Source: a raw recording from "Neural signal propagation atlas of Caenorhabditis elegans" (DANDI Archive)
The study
The authors stimulate single head neurons of C. elegans one at a time with light, image calcium across the head, and compare how activity passes between neurons with the anatomical wiring.

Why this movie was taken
It is a 59 s excerpt from one of many recordings made to build the atlas, not chosen for what it shows. The animal is an immobilized, awake young adult, wild-type background (AML462), with nuclear GCaMP6s and a light-activated actuator (GUR-3/PRDX-2) throughout its neurons. Left: fluorescence; small spots are neuronal nuclei, brighter with more calcium; much larger blobs are probably not neurons. Right: dF/F against the first 7 s, orange up, blue down, saturating at ±69%; movement gives paired orange and blue edges. A ring marks the laser's aim from 3 s before a pulse, red during it. Two-photon pulses: ASHR, 7.6 to 8.1 s (42% from left, 67% from top of each panel); MI, 38.3 to 38.8 s (25%, 77%). A flash only during a pulse can be artefact. Each of 119 frames (2 per second) is a maximum projection of about 25 planes, so depth is lost; right-panel frames are averaged with the one before. No motion or bleaching correction; scale not recorded; the picture may be rotated or mirrored.

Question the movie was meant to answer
Does calcium change in the targeted neuron or in other neurons around each pulse, and if so where, when and in which direction?

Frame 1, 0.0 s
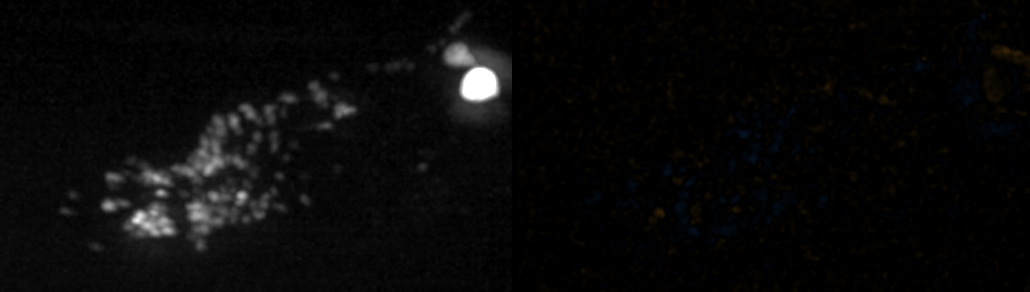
This is the head nervous system of an awake, immobilized worm, with each neuron reporting calcium from its nucleus. The neurons are packed into ganglia around the nerve ring, where their processes exchange signals through chemical synapses, gap junctions and diffusing neuropeptides. Most worm neurons signal with graded voltage changes, which open calcium channels. Nuclear GCaMP6s follows the resulting calcium with some delay.

The dense nuclei are the head ganglia. The aim points for MI, a pharyngeal neuron, and ASHR, a lateral nociceptor, suggest that the nose lies toward the MI end. The thin file of nuclei leading away from it is then probably the start of the ventral cord. The large, very bright bodies beyond are probably not neurons.

The experiment will drive ASHR, then MI, through the light-activated GUR-3/PRDX-2. ASH is known to excite the circuit for backward escape, so its pulse could recruit partners, whereas MI belongs to the largely separate pharyngeal network.

For now the network is unstimulated and near its baseline: nuclei show only weak, scattered deviations in both directions, consistent with noise, slight movement or modest spontaneous activity. Differences in nuclear brightness reflect reporter expression and overlap in depth as well as calcium.

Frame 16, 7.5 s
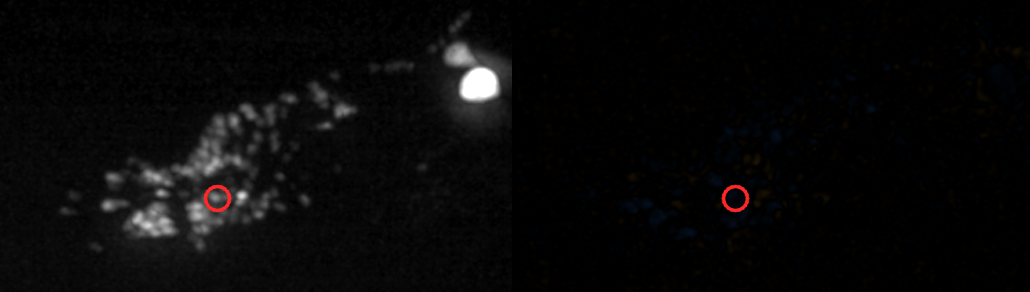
The head network stays close to rest up to the ASHR pulse, which begins at about the time of this frame. No neuron makes a sustained calcium rise or fall. The faint deviations change sign from moment to moment, and the slight dimming of nuclei in the anterior cluster near 6 s, still weakly present now, is shallow and shared by neighbours, so small tissue movement or focus drift explains it as well as a real calcium drop. Since these seconds also define the baseline, small values are partly expected, but a large transient would still have stood out.

ASHR itself shows no clear change as the light arrives. In other work, GUR-3 with PRDX-2 makes neurons excitable by light, probably through peroxide sensing. Depolarization must then open calcium channels and calcium must reach the nucleus, so a lag is expected. This quiet state makes later, lasting changes easier to detect, though spontaneous activity could still mimic a response.

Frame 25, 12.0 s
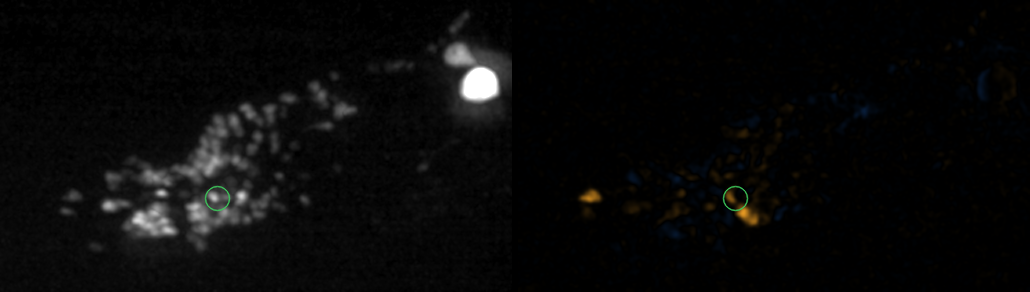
Calcium is now rising in ASHR and in at least two places outside it after the pulse. ASHR nearly doubles in brightness during the light, when artefact is possible, but its nucleus then stays about 20 to 40% above its starting level from 8.5 to 12 s. The cell has hardly moved, so this probably includes light-driven calcium entry. It lies a little off the aim's centre, so the dark gap beside it is the space before the next nucleus, not a dip in ASHR.

A neuron at the nose end starts to brighten by about 9 s and has more than doubled by 12 s, with a weaker companion. Just behind ASHR, a patch of one or two neurons climbs steeply from about 10 s. Neither has a matching fall beside it, so calcium entry explains them better than displacement.

The slow climbs could reflect graded synaptic or peptide signalling plus nuclear reporter lag. Stray light reaching the patch is possible, and one trial cannot exclude spontaneous activity. Meanwhile a nucleus toward the ventral cord is about a fifth dimmer by 11 to 12 s, the first sign of a fall, which began too close to the pulse to assign a cause.

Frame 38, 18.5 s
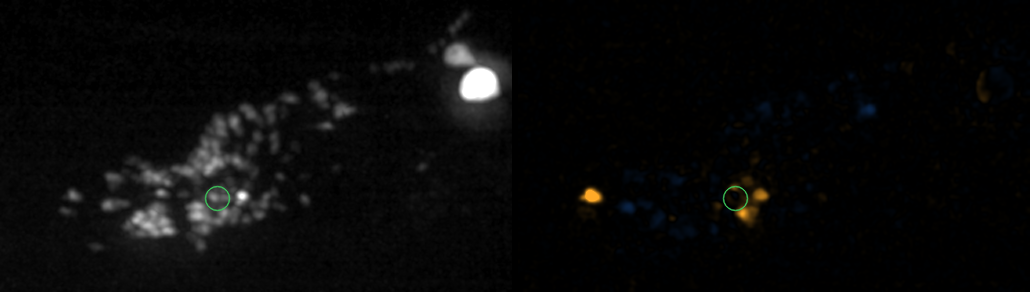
Calcium outside ASHR outlasts the light by ten seconds, while ASHR itself returns to rest. ASHR is still about 20 to 30% raised at 13 to 14.5 s, then falls to near its starting level by 16 to 18.5 s. A modest transient of this kind fits depolarization by the pulse, followed by calcium clearance.

The main nose-end neuron keeps gaining calcium, from a little over twice its starting brightness at 12 s to more than three times by 15 to 18.5 s. The change display is already saturated there, so its flat look hides a continuing rise. The patch behind ASHR peaks at about 13 to 15.5 s and then weakens. A bright nucleus further back is clearly raised from about 16 s, and a small neighbour rises from 12 s, strongest at 13.5 to 15.5 s, with flicker that may be partly focus.

These rises could reflect recurrent or peptide signalling or persistent calcium currents, but also spontaneous activity. The nucleus toward the ventral cord has lost over a quarter of its brightness. Most other nuclei hold steady, so bleaching alone does not explain it; falling calcium or a local depth shift could. Weak dips also appear in the anterior cluster.

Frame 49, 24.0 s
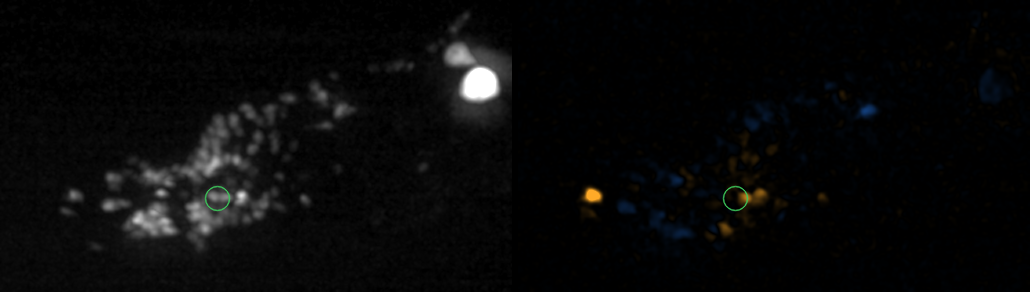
The responses outside ASHR now separate in time: the nose-end neuron reaches its peak as the patch behind ASHR collapses. The nose-end neuron is brightest at about 19.5 to 20.5 s, nearly four times its starting level, then eases to roughly three times by 24 s, although the saturated display makes it look like a plateau. The patch drops between 19 and 21 s and is nearly gone by 24 s. Neighbours that rose after the same pulse therefore do not share one time course. Longer input or a more persistent calcium current could prolong the nose-end signal, whether evoked or spontaneous.

A separate neuron at ASHR's rear edge gains calcium steadily, from a small rise at about 17.5 s to almost twice its starting brightness by 24 s, while ASHR stays near baseline. The two nuclei are resolved, so a late network response or spontaneous activity explains this better than ASHR's displaced signal. The bright nucleus further back stays raised but flickers. A small spot beside this region appears from about 22 to 23 s.

The nucleus toward the ventral cord keeps sinking, now about 40% down. Anterior dips stay weak and variable, so slight movement or focus drift remains likely for them.

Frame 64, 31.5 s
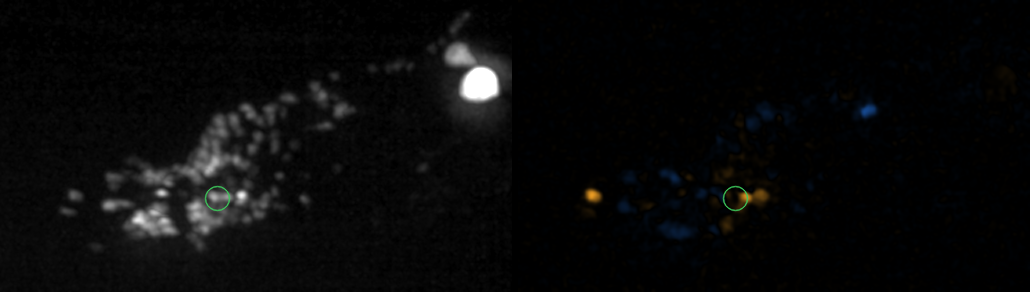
The nose-end neuron is clearing its calcium gradually. It still holds about three times its starting brightness at 26 s, falls to half its peak rise by about 28.5 s, and is a little over twice its start by 31.5 s. The decline began soon after 20 s; it looks sudden from 28 s only because the signal then drops back into the display's range. This slow fall probably means that its drive or persistent calcium current is waning, so calcium is pumped out faster than it enters. The weaker companion flickers closer to baseline.

The separate neuron at ASHR's rear edge is strongest at 24.5 to 26 s, nearly twice its starting brightness, and stays well raised. The bright nucleus behind it remains raised but fluctuates. Their sideways positions barely change, so displacement is a weak explanation, though depth shifts may add flicker. The small spot nearby has now lasted, strongest near 26 s and fading since, so it is more credible as a neuron, though its start about 15 s after the pulse makes a direct response unlikely.

The nucleus toward the ventral cord has lost nearly half its brightness and is still sinking, while shallow anterior dips persist.

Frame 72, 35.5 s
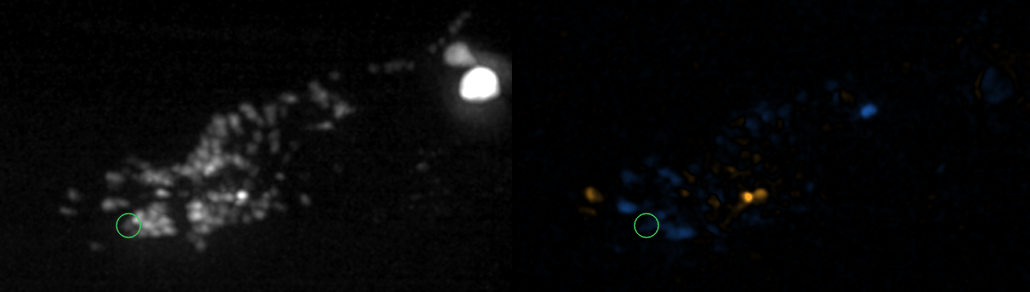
The network is still not back at rest as the aim moves to MI. The nose-end neuron keeps losing calcium, from a little over twice its starting brightness at 32 s to about one and a half times at 35.5 s. Frame-to-frame flicker rides on this decline. MI and ASHR also dim at 35.5 s, so depth sampling probably adds to the flicker, while a waning persistent current or fading input can explain the trend.

The neuron at ASHR's rear edge and the bright nucleus behind it stay raised 28 s after the ASHR pulse, long enough for spontaneous activity to contribute. The rear-edge neuron looks sharper at 35.5 s partly because the ring no longer overlies it. The weak rises around ASHR fade.

One anterior nucleus near MI dips to about a third below its start, perhaps a real calcium fall, and the nucleus toward the ventral cord is now down by about half. The large body keeps switching sign, so drift remains possible for the weaker changes. MI has slipped to about 10 to 15% below its start, so its response must be judged against the level just before its pulse.

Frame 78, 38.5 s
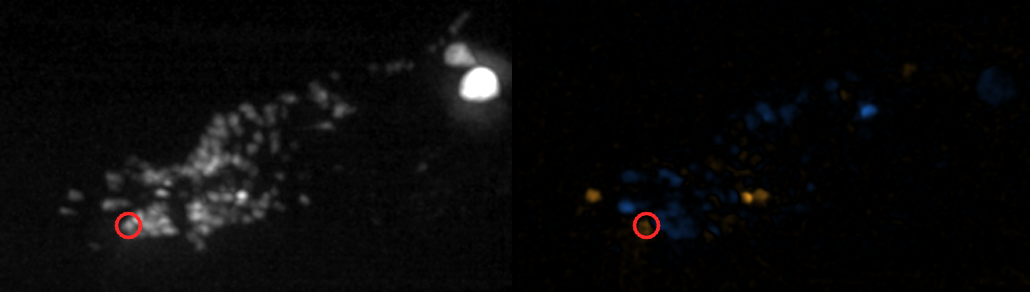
MI shows its first positive signal as its pulse begins, but this is not yet convincing evidence of calcium entry. The nucleus sits about 13% below its starting level through 38 s, then nearly doubles in brightness at 38.5 s, together with a faint haze close around it; averaging with the previous frame makes the change look weaker. In two sister recordings, pulses aimed at other neurons gave similar flashes that mostly vanished by the next frame, so scattered laser light fits at least as well as GUR-3-driven depolarization. A rise that outlasts the light would be the stronger test.

The network is still carrying earlier activity. The nose-end neuron fluctuates at a reduced level, lower at 36 to 37.5 s. The neuron at ASHR's rear edge stays raised, while the nucleus behind it fades near 36 s and recovers by 36.5 to 37 s. ASHR itself is slipping below its starting level before MI's light arrives. A small nucleus along the ventral cord file brightens faintly from about 37 s, also too early to be an MI response.

The anterior nucleus near MI is about a third low and the one toward the ventral cord more than half low. Their persistence suggests reduced calcium, although some focus drift cannot be excluded.

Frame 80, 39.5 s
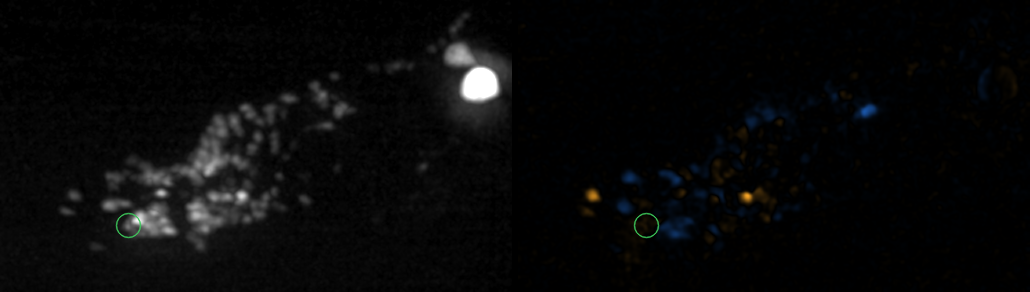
MI's pulse flash has gone, but a smaller calcium rise seems to be starting underneath it. The bright flash disappears within half a second of the pulse, too fast for nuclear GCaMP6s, so most of it was probably scattered laser light. MI does not return to its pre-pulse level, however. It had been about 13% below its starting brightness, and it is about 5% above at 39.0 s and 20% above at 39.5 s. That is several times its usual flicker and rising, as expected if depolarization has begun to admit calcium that reaches the nucleus late. The averaged change display almost hides this, because it compares MI with the start of the recording rather than with the moment before the pulse.

The nose-end neuron and its weaker companion flicker at their reduced level without a clear new rise. Paired edges across the ganglia and large body show slight tissue movement.

The neuron at ASHR's rear edge stays high while the nucleus behind it weakens, and the faint ventral cord rise fades. The anterior nucleus near MI is less depressed, while the one toward the ventral cord remains low.

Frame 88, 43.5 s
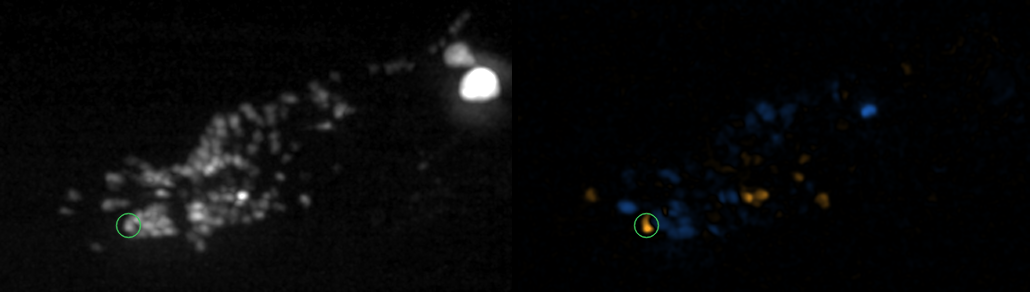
MI is now accumulating calcium, almost certainly in response to its own pulse. Its nucleus brightens quickly from 39.5 to 40.0 s, is close to its maximum by 40.5 s, less than 2 s after the light ends, and stays high through 43.5 s. Scattered light cannot explain a rise that outlasts the pulse. The short lag fits GUR-3/PRDX-2 signalling followed by calcium entry into the nucleus. The crescent shape comes partly from bright neighbours against MI, and its position barely changes, so displacement is unlikely.

A nucleus at the rear of the ganglia starts to rise at 40.0 s, about 1.5 s after MI's pulse, and is roughly half again as bright by 42 to 43.5 s. A second rear nucleus follows from about 42 s. The first was flat for 40 s beforehand, so it is the best candidate for a neuron driven after MI, though it could be spontaneous.

The nose-end neuron weakens from 43 s, so no lasting rise follows there. The neuron at ASHR's rear edge eases. The dip in front of it is ASHR itself, now about a quarter below its starting level and falling since before MI's pulse. The nucleus toward the ventral cord stays low.

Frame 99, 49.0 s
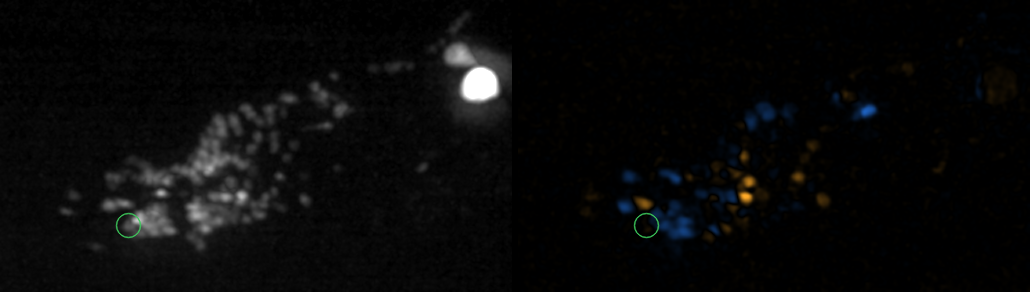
MI's calcium rise is clearing while a wave of activity spreads through a few rear nuclei. MI falls to about half its peak rise by 44 to 46 s, is down to about a fifth above its start by 47.5 to 48.5 s and reaches baseline at 49 s, about 10.5 s after the pulse. A prompt rise followed by gradual decay suits a light-evoked transient: MI repolarizes, its calcium channels close, and calcium is pumped out.

At the rear of the ganglia, two more small nuclei join the two already rising, from about 44 s, and all four are strongest near 46 to 47.5 s, about half to three quarters above their starting levels. Nuclei between them stay flat, and this region does not move, so calcium entry fits better than displacement. They could be late followers of MI or a shared spontaneous event. A nucleus beside MI also brightens from 44 s, most clearly at 48.5 to 49 s.

Near ASHR, the small neighbour that had risen after ASHR's pulse rises again from 46.5 s and nearly doubles, and a nucleus across from ASHR begins to climb at the same time. The rear-edge neuron strengthens, the bright nucleus behind fades, and ASHR drops to about a third below its start. The nose-end neuron keeps fading.

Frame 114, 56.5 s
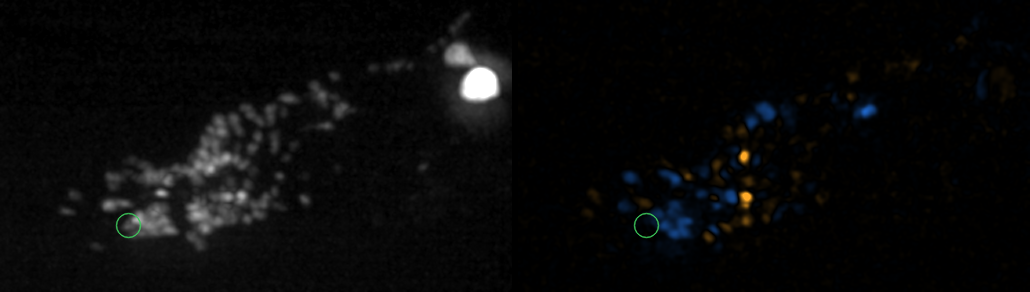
MI stays at rest after its transient, and nearby activity is subsiding while another neuron rises. MI's nucleus is back near its starting level, so its calcium has probably been cleared. The nucleus beside it fades after 50 s and is nearly gone by 56.5 s, and the four raised nuclei at the rear decline more slowly.

In the ganglia across from ASHR, a small nucleus climbs unevenly from a level already raised at the start of this interval, passes three quarters above its start at 49.5 to 50 s, dips, and doubles by 55 to 56.5 s. Its steady rise without a matching fall favours calcium entry, but its onset about 8 s after MI's pulse makes spontaneous or slow network activity more likely than direct drive.

ASHR keeps dimming, from about 40% to more than 50% below its start, while the neuron at its rear edge stays nearly twice as bright as at first. These are separate nuclei with opposite slow trends, and the tissue around them does not slide, so simple sideways displacement is unlikely. ASHR may be losing calcium or sinking out of the imaged depth. The recently raised neighbour fades, the nose-end neuron nears baseline, and the nucleus toward the ventral cord remains lowest.

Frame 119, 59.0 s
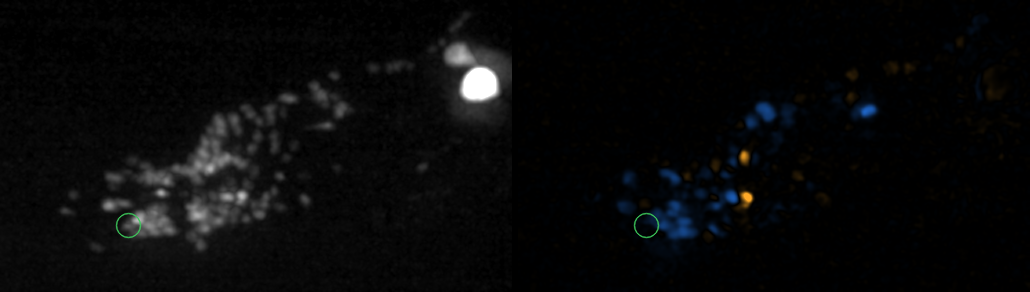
The network ends the recording without a new response, and the late neuron across from ASHR is past its peak. Its calcium signal is strongest at about 56.5 to 57 s, just over twice its start, then eases by 59 s while staying clearly raised, so calcium entry is probably slackening. The neuron at ASHR's rear edge stays nearly twice as bright as at first, while ASHR ends about 60% down.

MI stays near baseline. The bright cluster next to it sits about a third below its start, yet rear nuclei have hardly dimmed on average, so uniform bleaching is not enough; a local depth shift or a real calcium fall could contribute. The nucleus toward the ventral cord ends about 65% down, too deep for bleaching seen elsewhere, and probably reflects falling calcium or loss of focus.

Across the movie, MI's reversible transient is the clearest response in a targeted neuron, and ASHR shows a weaker transient after its own pulse. The nose-end rise and the patch behind ASHR are the strongest candidates for spread from ASHR, and the rear nuclei for spread after MI, but single trials cannot separate these from spontaneous activity.

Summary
The worm's head neurons exchange signals through synapses, gap junctions and peptides, and nuclear GCaMP6s reports the resulting calcium with a lag. The network stayed near rest until light reached ASHR at 7.6 s. ASHR flashed, then stayed about 20 to 40% raised to near 14.5 s and was back at baseline by 16 to 18 s. A nose-end neuron began rising by about 9 s, peaked near 20 s at almost four times its starting brightness, and declined smoothly, nearing baseline after 50 s. A patch behind ASHR peaked at 13 to 15.5 s and had nearly gone by 24 s, while a bright nucleus further back and a separate neuron at ASHR's rear edge rose later and lasted much longer. After MI's pulse at 38.3 s, a flash faded and MI's calcium rose from about 39.5 s, was near maximal from 40.5 to 43.5 s and cleared by 49 s. Four rear nuclei rose between 40 and 44 s and were strongest near 47 s. A neuron across from ASHR climbed from 46.5 s to a peak near 57 s. ASHR sank well below its start from about 35 s, and a nucleus toward the ventral cord fell steadily throughout.

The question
The movie answers it partly. Both targets respond upward. MI gives the clearest response: nearly doubled by 40.5 s and near baseline by 49 s. ASHR's is weaker but outlasts its light by about 6 s and exceeds any similar-length step upward away from the pulses. After ASHR's pulse, calcium rises at the nose end (by 9 s) and just behind ASHR (from 10 s), with a small neighbour from 12 s and a bright nucleus clearly raised from 16 s. After MI's pulse, one rear nucleus rises from 40 s, a second from 42 s and two more from about 44 s; these are candidate followers. Decreases are slow, and none is firmly tied to a pulse: ASHR's late fall began before MI's light. One trial per target cannot separate spread from spontaneous activity.

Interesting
1. The nose-end neuron peaks about 12 s after ASHR's pulse and takes roughly 9 s to lose half its rise, while the patch behind ASHR peaks earlier and falls faster. It may have a persistent calcium current or recurrent input. The different time courses are clear, although the saturated change display makes the nose-end signal look like a plateau; the cause is uncertain. Repeated ASHR pulses, mock pulses and mutants lacking synaptic or peptide release would test it.

2. MI's rise builds within 2 s of its light, and four rear nuclei then rise one after another over about 4 s. The pharyngeal network joins the rest of the nervous system through only the RIP neuron pair (PMC8989417), so spread from MI might use RIP or diffusing peptides, or the rear event might be spontaneous. I am confident that these nuclei rose, not that MI caused it. Repeated MI pulses, RIP ablation and release-deficient mutants would separate these.

3. The nucleus toward the ventral cord loses about 65% of its brightness in a smooth decline that starts near or before ASHR's pulse, and ASHR loses about 60% from about 35 s, while the median nucleus barely changes. Each may have been active at first and then fallen silent, been inhibited, or slipped out of the imaged depth. Uniform bleaching cannot explain so local a loss. Confidence in a calcium cause is moderate to low. Motion-corrected tracking with a calcium-insensitive reference and NeuroPAL identification, with and without stimulation, would help.

